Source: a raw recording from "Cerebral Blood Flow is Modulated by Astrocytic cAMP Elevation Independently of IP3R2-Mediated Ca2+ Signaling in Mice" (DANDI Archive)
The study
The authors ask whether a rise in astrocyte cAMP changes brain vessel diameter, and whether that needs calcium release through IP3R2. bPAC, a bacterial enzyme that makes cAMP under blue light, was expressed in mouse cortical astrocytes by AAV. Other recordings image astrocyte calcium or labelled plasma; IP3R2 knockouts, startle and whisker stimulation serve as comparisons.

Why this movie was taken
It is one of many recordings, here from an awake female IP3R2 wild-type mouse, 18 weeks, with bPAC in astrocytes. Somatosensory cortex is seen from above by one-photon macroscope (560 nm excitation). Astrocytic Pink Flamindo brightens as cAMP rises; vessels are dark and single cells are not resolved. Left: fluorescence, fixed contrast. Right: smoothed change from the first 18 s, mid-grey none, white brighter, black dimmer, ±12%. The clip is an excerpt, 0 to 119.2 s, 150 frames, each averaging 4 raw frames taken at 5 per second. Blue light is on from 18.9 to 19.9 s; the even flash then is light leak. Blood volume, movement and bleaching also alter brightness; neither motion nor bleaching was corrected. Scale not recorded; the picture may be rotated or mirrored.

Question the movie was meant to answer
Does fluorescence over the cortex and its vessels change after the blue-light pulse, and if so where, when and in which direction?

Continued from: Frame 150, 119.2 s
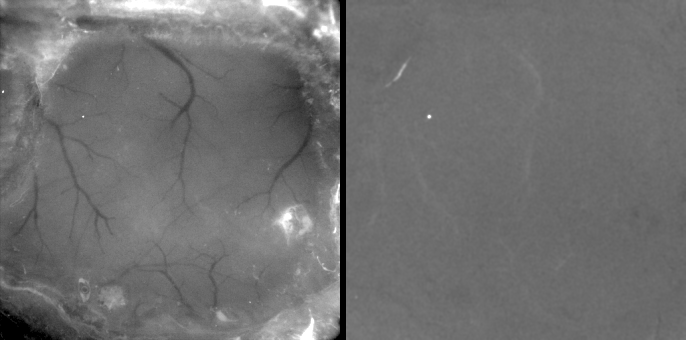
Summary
Astrocytes lie between neurons and vessels. Here bPAC lets blue light make cAMP inside them, Pink Flamindo reports it, and blood darkens the view. Astrocyte cAMP was steady until the pulse at 18.9 s. Light leak hid the first second and still added a few percent at 20.0 s. By 20.8 s Pink Flamindo was brighter across the parenchyma, about 7% over the lower central cortex. It climbed to nearly 11% at about 30 s, fell from about 34 s, was at roughly half its peak near 55 s and was a trace by 75.2 s. Continued bPAC activity in the dark, with a decay of about ten seconds in other work (PMC8522238), followed by phosphodiesterase clearance, probably explains this course; bleaching and blood volume may have deepened the decline.

The vessels fluctuated without lasting calibre change. Around 55 s and more clearly near 79 s, fine branches darkened, trunks lightened and parenchyma dimmed, probably from arteriolar dilation lasting a few seconds. By 119.2 s parenchyma and window margins alike were about 2% below baseline, with faint trunk traces.

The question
Partly answered. Over the cortex, fluorescence rises after the pulse, strongest over the lower central parenchyma, and returns toward baseline within about a minute (20.8, 30.4, 43.2, 55.2, 75.2 s). The 19.2 s flash is not a response. A second recording of the same mouse repeats the place and time course, and two knockout recordings also brighten, so the rise probably does not need IP3R2. A cAMP rise is the likeliest cause. Direct brightening of the sensor is less likely, being small in cultured cells without bPAC (PMC5544736), but without a bPAC-negative control it and blood-volume effects are not excluded.

Over the vessels, changes are transient and mixed in direction: fine branches darken at 20.8, 26.4 and 36.0 s and, most strongly, at 55.2 and 79.2 s, when the trunks lighten. Similar trunk and branch changes, weaker, occur before the pulse, so none can be tied to it. While the cortex is bright, the fine oblique branch also stays darker in step with the tissue signal. Blood shielding the tissue would do this, and a small sustained dilation cannot be separated from it.

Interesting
Fine branches and trunks change in opposite directions near 79 s, including where an arching vessel crosses a lighter one. The oblique branch looks about a tenth wider, while the trunks lose about a fifth of their contrast without narrowing measurably. The brain does not shift, so this could be arterioles dilating while veins carry better-oxygenated blood. Fairly sure. The trunks lighten a second or two early, which resembles the draining-vein decrease at running onset in awake mice (PMC11931294). Test with labelled plasma, two-wavelength oximetry, and pupil and locomotion records.

The fine oblique branch and the arching vessel darken about a second after the pulse, and do so at 20.8 to 21.6 s in the second recording of this mouse too. This could be a fast astrocyte effect, arousal, or light relaxing vessel muscle, as reported in mice without opsins (PMC5290324). Low confidence, because the change is small here and similar ones occur at other times. Repeat the pulse in mice without bPAC, measuring the branch's diameter over many trials.

The bright marginal patch gains only about half as much as the cortex beside it (20.8, 43.2 s), and this contrast mostly fades as the response ends. Autofluorescent, scarred or sensor-saturated tissue would do this; movement would not, since nothing shifts. Moderately sure. Test with histology for bPAC, Pink Flamindo and GFAP, and a forskolin challenge.

